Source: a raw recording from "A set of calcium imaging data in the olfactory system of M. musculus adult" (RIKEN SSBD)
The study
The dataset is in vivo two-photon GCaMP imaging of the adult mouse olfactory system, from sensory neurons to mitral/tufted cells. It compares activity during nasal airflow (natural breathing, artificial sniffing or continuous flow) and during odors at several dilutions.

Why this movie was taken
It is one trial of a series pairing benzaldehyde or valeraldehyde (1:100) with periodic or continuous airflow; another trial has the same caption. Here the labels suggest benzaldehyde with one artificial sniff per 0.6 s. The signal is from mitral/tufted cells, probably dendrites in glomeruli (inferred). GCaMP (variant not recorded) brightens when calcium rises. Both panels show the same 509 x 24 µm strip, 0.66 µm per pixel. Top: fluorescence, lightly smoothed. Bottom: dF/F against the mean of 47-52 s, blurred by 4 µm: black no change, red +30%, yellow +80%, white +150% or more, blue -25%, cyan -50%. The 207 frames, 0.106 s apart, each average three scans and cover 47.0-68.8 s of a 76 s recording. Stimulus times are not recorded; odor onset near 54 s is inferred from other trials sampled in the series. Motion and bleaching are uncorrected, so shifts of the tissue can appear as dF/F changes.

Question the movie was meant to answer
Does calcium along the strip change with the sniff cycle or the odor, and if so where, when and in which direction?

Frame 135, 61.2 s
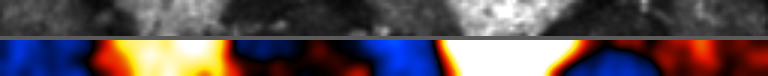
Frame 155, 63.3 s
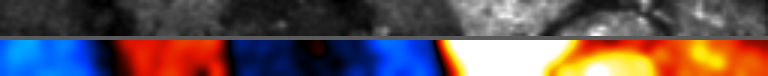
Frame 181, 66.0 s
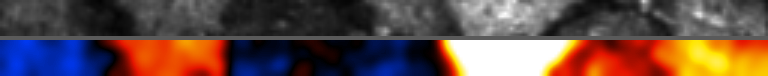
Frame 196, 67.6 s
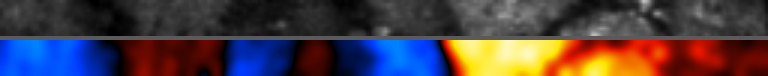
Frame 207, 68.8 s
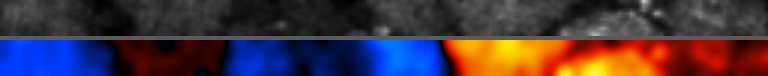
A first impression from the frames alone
Responses grow after the probable odor end and exceed those late in odor. Seen: the first odor burst passes +100% (55.1 s), later odor bursts weaken to about +45%, one sniff is missed near 61.2 s (about -13%), then bursts grow from about +70 to +120% by 63.3 s and still pass +100% at 67.5 s. Passive odor clearance should make responses shrink, as they do in the territory beside the first glomerulus. Inference: the glomerulus is driven best by low odor or at odor onset and suppressed by sustained odor, through receptor adaptation, presynaptic inhibition or input from other glomeruli. The missed beat argues against simple carry-over of the odor response.

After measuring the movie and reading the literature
Smell unit fires harder, later, after odor ends
In 2 of 2 trials with pulsed benzaldehyde and pulsed air, one mouse olfactory glomerulus weakened during the odor and then, about a second after its last odor burst, returned with sniff-locked bursts that grew for about 3 seconds, passed its original response and came at a nearly opposite moment of the sniff cycle; the cause is untested.

Untested first: nasal odor, sensory input and inhibition were not measured, stimulus times are inferred, and continuous airflow with benzaldehyde is one trial. What follows concerns one glomerulus.

Seen. In 2 of 2 benzaldehyde trials with pulsed air, the arched glomerulus responds strongly to the first odor pulse, then its bursts shrink. About 6 s later, when odor appears to end, it falls slightly below baseline, then bursts again. These bursts grow for about 3 s and pass the first odor burst. Displayed dF/F maxima are +113, +49 and +131% (first, late odor, after) in one trial and +99, +53 and +119% in the other. Every arch pixel exceeds its late-odor level; 72-75% exceed the first burst. With valeraldehyde (0 of 3) it is silent afterwards. With benzaldehyde under continuous air (0 of 1) it neither weakens in odor nor bursts afterwards; it only rises slowly.

The first reader missed timing. The bursts return +217 and +225 degrees later in the 0.6-s cycle (or equally 143 and 135 earlier), while a glomerulus paced by the air moves -4 degrees. The 'missed beat' is a 0.9-1.0 s gap made of one cycle plus this delay, so it does not itself argue against residual odor.

Motion (at most 0.8 pixel beside the arch), slow drift, neighbour light and the averaging of scans (even and odd frames agree) do not explain this. The excerpt stops at 68.8 s, so the full decay is unseen, and absolute gray-panel percentages are inflated by clipping.

Inferred. Two neighbours keep beating for 4-8 s under pulsed air but fade within 2-4 s under continuous air, so lingering odor is likely. A sensitive glomerulus depressed by strong repeated odor, recovering while traces remain, fits best (about 50%). A bulbar OFF response is a serious rival (about 30%).

Against my reading: recovery did not consistently match that of a suppressed glomerulus (r 0.20, 0.93, 0.97); recovery alone does not predict the phase change; modulation depth did not clearly rise in the second trial (0.67 to 0.62; though a check gave a rise); and two neighbours also briefly overshoot after odor. Odor-valve timing could contribute, although glomeruli shift by different amounts, -25 to +225 degrees.

Nearest print: PMC13066794 reports persistent OFF activity in mouse glomeruli, and PMC11908152 rise-then-fall dose curves. Left as new is one glomerulus weakening in odor, then returning larger at a changed sniff phase, only with pulsed air in these trials. The source paper could not be read and may plot it. Deciding tests: measure nasal odor with a photoionisation detector, image sensory axons here, and present benzaldehyde dilutions with the same pulses, scoring phase as well as size.

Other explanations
1. Bulbar OFF/rebound (release from inhibition), paced by air pulses, with no residual odor needed: about 30%. For: new phase, prompt start, lasts >7 s, slow rise also under continuous flow, known OFF activity (PMC13066794). Against: B and F_sust, excited in odor, also keep beating and decay, which suggests odor remains. 
2. Delivery: odor rises again or late, or odor and air pulses have different timing, giving the phase change: about 12%. Against: after odor the shifts differ by glomerulus (arch +217/+225, B +139/+135, F_sust +91/+92, right edge +35/+36, A_left -25/-14, E_mid -4/-4 deg), so one common timing shift cannot explain them; from 61.5 s B falls while the arch rises. Valve timing is not recorded, so not excluded as a part. 
3. Potentiated pre-odor airflow response: about 5% for the arch (post phase 168-183 deg from its weak pre-odor phase). Likelier for the right-edge glomerulus, whose post phase is within 5-12 deg of its pre-odor phase in 4 of 4 periodic trials. 
4. Lateral inhibition from the large neighbours as sole cause of in-odor weakening: not favoured; they are equally active under continuous flow (1 trial), where the arch does not weaken. 
5. Motion, focus, bleaching, bleed-through, averaging: about 2%.

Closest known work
Nearest: PMC13066794 (opened): two-photon mouse M/T glomeruli; OFF responses distinct from and anticorrelated with ON responses, persisting after odor; attributed to release from inhibition and adaptation. Same: odor-specific post-odor rise in M/T glomeruli. Left as new: one glomerulus doing both, with a sniff-phase change, and dependence on pulsed air; not found in the passages read. 
PMC11908152 (opened, a check, preprint): nearly half of M/T glomeruli rise then fall with concentration (benzaldehyde among the odors). Same: stronger stimulus, smaller response. Differs: no wash-out found in passages read. 
PMC6397952 (opened): M/T cells signalling concentration decrements between sniffs; spikes. 
PMC3578271 (opened): OFF responses in juxtaglomerular neurons; different cells. 
PMC6597857 (opened): artificial inhalation imaging; diverse M/T latencies not explained by sensory input; wash-out not found. 
PMC4672005 (abstract only): adaptation and concentration affect M/T time courses similarly. 
PMC4585128 (abstract only): glomerular habituation attributed to reduced peripheral input.

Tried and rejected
Bleed-through from the bright neighbour (their post-odor phases differ by about 170-190 deg). Movement. Shift of the air-pulse rhythm (E_mid -4 deg). Frame averaging (even/odd frames agree). Right-edge glomerulus with benzaldehyde: grows post-odor (about 53 to 175%) but stays below its odor level (about 285%). Left-end registration failed (spurious 80 px shifts from brightness changes). 'Missed beat' as a skipped sniff: replaced by a delay. Shared recovery with A_left: inconsistent, so no longer used as support. Larger modulation depth in both trials: method-dependent in Bz36, so not claimed.

